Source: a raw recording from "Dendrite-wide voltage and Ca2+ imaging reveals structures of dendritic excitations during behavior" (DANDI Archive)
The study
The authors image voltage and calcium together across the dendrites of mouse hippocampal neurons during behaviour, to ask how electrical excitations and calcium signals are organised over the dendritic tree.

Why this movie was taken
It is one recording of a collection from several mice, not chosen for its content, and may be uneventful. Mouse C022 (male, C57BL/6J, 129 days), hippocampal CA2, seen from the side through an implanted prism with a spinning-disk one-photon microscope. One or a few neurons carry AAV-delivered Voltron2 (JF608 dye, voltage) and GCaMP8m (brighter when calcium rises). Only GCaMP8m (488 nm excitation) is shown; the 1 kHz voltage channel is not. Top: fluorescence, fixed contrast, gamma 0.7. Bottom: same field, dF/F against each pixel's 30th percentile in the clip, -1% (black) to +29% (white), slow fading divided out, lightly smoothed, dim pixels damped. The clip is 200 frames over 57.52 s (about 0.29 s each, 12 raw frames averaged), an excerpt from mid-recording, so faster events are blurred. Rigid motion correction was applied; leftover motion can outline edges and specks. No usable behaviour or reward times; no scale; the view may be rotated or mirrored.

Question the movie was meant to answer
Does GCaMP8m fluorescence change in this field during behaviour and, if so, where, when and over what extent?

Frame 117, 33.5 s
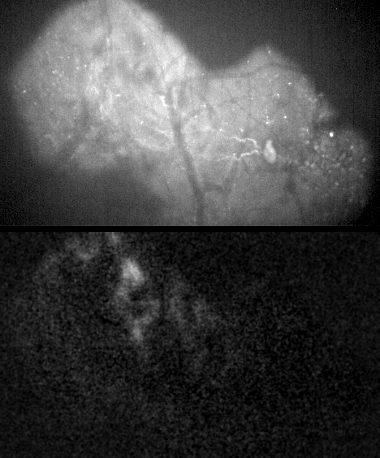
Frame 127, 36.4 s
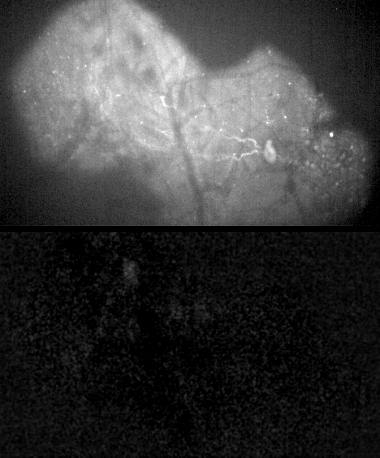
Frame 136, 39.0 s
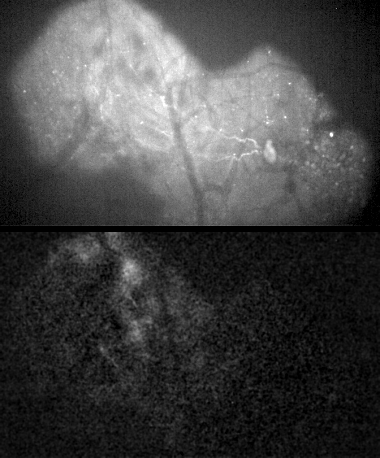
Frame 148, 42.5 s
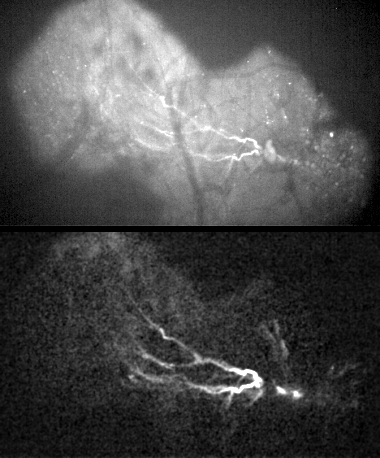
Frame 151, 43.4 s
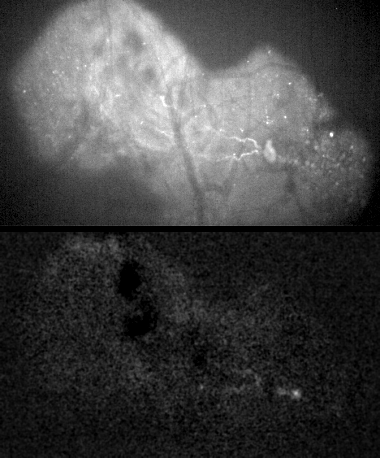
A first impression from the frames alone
Calcium enters one long branch while a near-body response of about equal strength earlier stayed proximal. Seen: at frame 131 GCaMP8m fills both winding processes and follows a single long branch far beyond the vessel, while the upper long branch stays dark. At frame 94 the near-body signal is similarly strong but no long branch is traced. Inference: near-body strength does not decide how far calcium spreads. Back-propagation may pass some forks and fail at others, or local synaptic input may boost one branch. This is a natural test of branch-selective excitation in CA2 in vivo, but there is only one event of each kind.

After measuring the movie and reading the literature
One dendritic branch lights beyond its share
In one brief event in a hippocampal CA2 neuron of a behaving mouse, calcium near the cell body rose to about a third of its maximum while one long branch reached its own full-event level and the upper long branch stayed dark; local excitation of that branch is the likeliest cause but was not tested.

The decisive tests, spike count and branch voltage, cannot be run on these files, and the case is one event in one cell.

This CA2 neuron usually lights in a graded way: small events stay in the two winding processes near the cell body, large ones fill the tree. Frame 131 breaks the pattern. Near-body calcium is about 37% of the full-tree level, yet one long branch reaches 0.093 and its tip 0.047, the tip's full-event value. The upper long branch, which controls show would have been visible, is at 0.001. Motion is negligible and no shifted path matches the signal.

The comparison with frame 94 is loose: 131 is about 40% stronger near the body. Frame 141 is a better match and leaves this branch nearly dark, but it is an onset frame. Of 11 intermediate frames, 1 is a clear outlier. Frame 58 is a milder case: a clean part of the branch is lit at 5 sd, about half the near-body signal.

The shape along the path separates the readings. With local background removed, the signal relative to full events falls to 0.20-0.25 along the trunk, then climbs along the branch to about 1, with one dip beside a vessel. Graded back-propagation does not predict that; local excitation does. At one clean site the branch has a similar amplitude in 131 and in six larger events, as a regenerative or all-or-none event would, though saturation would look alike. All-or-none invasion by a back-propagating spike therefore remains a real rival.

A crossing dendrite of another cell is also possible. Against it, the path runs to the lower trunk and its clean segment lights above 10 sd in 6 of 6 full-event peaks; for it, the junction is weak and lies at a vessel, and another dendrite in the field does fire alone. Averaging 12 raw frames cannot make the branch signal but could merge two successive events. The clip is 2,400 of 24,271 raw frames, so no rate can be given.

Five other movies gave no clear repeat, with a coarse test. The source preprint, identified through a citation, could not be opened. The nearest paper opened shows the same arrangement in CA3 slices, fast dendritic calcium spikes confined to one subtree; CA3 in vivo shows distal-dominant events, and CA2 slices show dendritic Na+ spikes. What is left is one CA2 example in an awake mouse, worth checking in the voltage channel.

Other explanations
1. Branch-selective, perhaps all-or-none, invasion by back-propagating spikes without local input, about 25%. For: similar branch amplitude in 131 and the six larger events; branch-specific and stochastic bAP failure is known (PMC8979587, PMC13050696). Against: in frame 141, at matched near-body strength, the upper branch and not this one is favoured, so a fixed bias is insufficient; the signal is lower on the trunk than on the branch.
2. The branch belongs to another cell active in the same frame, about 15%. For: dendrites cross here; an isolated left dendrite lights alone (18, 90, 91, 165); the distal-weighted ratio also fits a crossing dendrite; the junction with the trunk lies at a vessel and is weak (0.045-0.052, about 4-5 sd). Against: the path is continuous to the lower trunk at 131, and its clean segment lights above 10 sd in 6 of 6 full-event peaks and above 4 sd only within main-cell events. A thin upper-trunk branch runs alongside and may contribute to those peaks.
3. Vessel dimming hiding the upper branch, under 3%: ring-corrected traces and injected controls argue against.
4. Motion, noise or display scaling, under 2%: shift at most 0.06 px, shifted-path null, and all traces come from the fluorescence panel, not the clipped dF/F panel.
5. Averaging. Twelve raw frames per 0.29 s frame can merge a branch event and a somatic event that did not overlap, and make 141 (an onset) a weak match. This cannot create the branch signal but could create the apparent coincidence.

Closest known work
Nearest: PMC8612760 (passages opened), rat CA3 slices. Fast dendritically initiated Ca2+ spikes stay in the activated apical subtree, travel well distally, fail near the major bifurcation and evoke single somatic spikes. Same: one subtree strongly lit, weak elsewhere. Differs: CA3, slice, evoked, voltage recorded.
PMC13475495 (opened): in vivo mouse CA3. Fast dendritically initiated events with strong distal and weak somatic calcium (64 events shown, nine cells); single-branch events rare. Same: distal calcium out of proportion in behaving mice. Differs: CA3, two-photon, many events.
PMC8979587 (opened): cortical L2/3 slices; bAP calcium absent in some branches, present in sisters. Differs: structural and fixed.
PMC4270080 (opened): CA2 slices; dendritic Na+ spikes drive output, each secondary branch an independent route. Differs: no in vivo calcium map.
PMC13050696 (opened): review of variable bAPs.
Left as new: one CA2 example in an awake mouse, without voltage.

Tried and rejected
- A branch lead in frames 57 and 130: at 57 the excess is mostly a vessel-edge spot near (148, 122) seen at 56-58, with 1.9 sd in the clean segment; at 130 the null gives p = 0.22. No lead shown.
- Frame 58 as pure contamination: not upheld. The clean segment is 5.1 sd, so it is a milder, ambiguous case at the onset of a large event.
- The isolated left dendrite as another subtree of this cell: path does not overlay the cell's branches and the near-body signal is absent; owner unknown.
- Repeats in other movies: no segment stood out against distance. Distal-looking frames (rec_16245455 frame 52; rec_16245451 frame 122) may be other cells and are not counted.
- Refutation by a proportional upper-branch rise: not met. Refutation by ownership of the branch: not fully excluded.

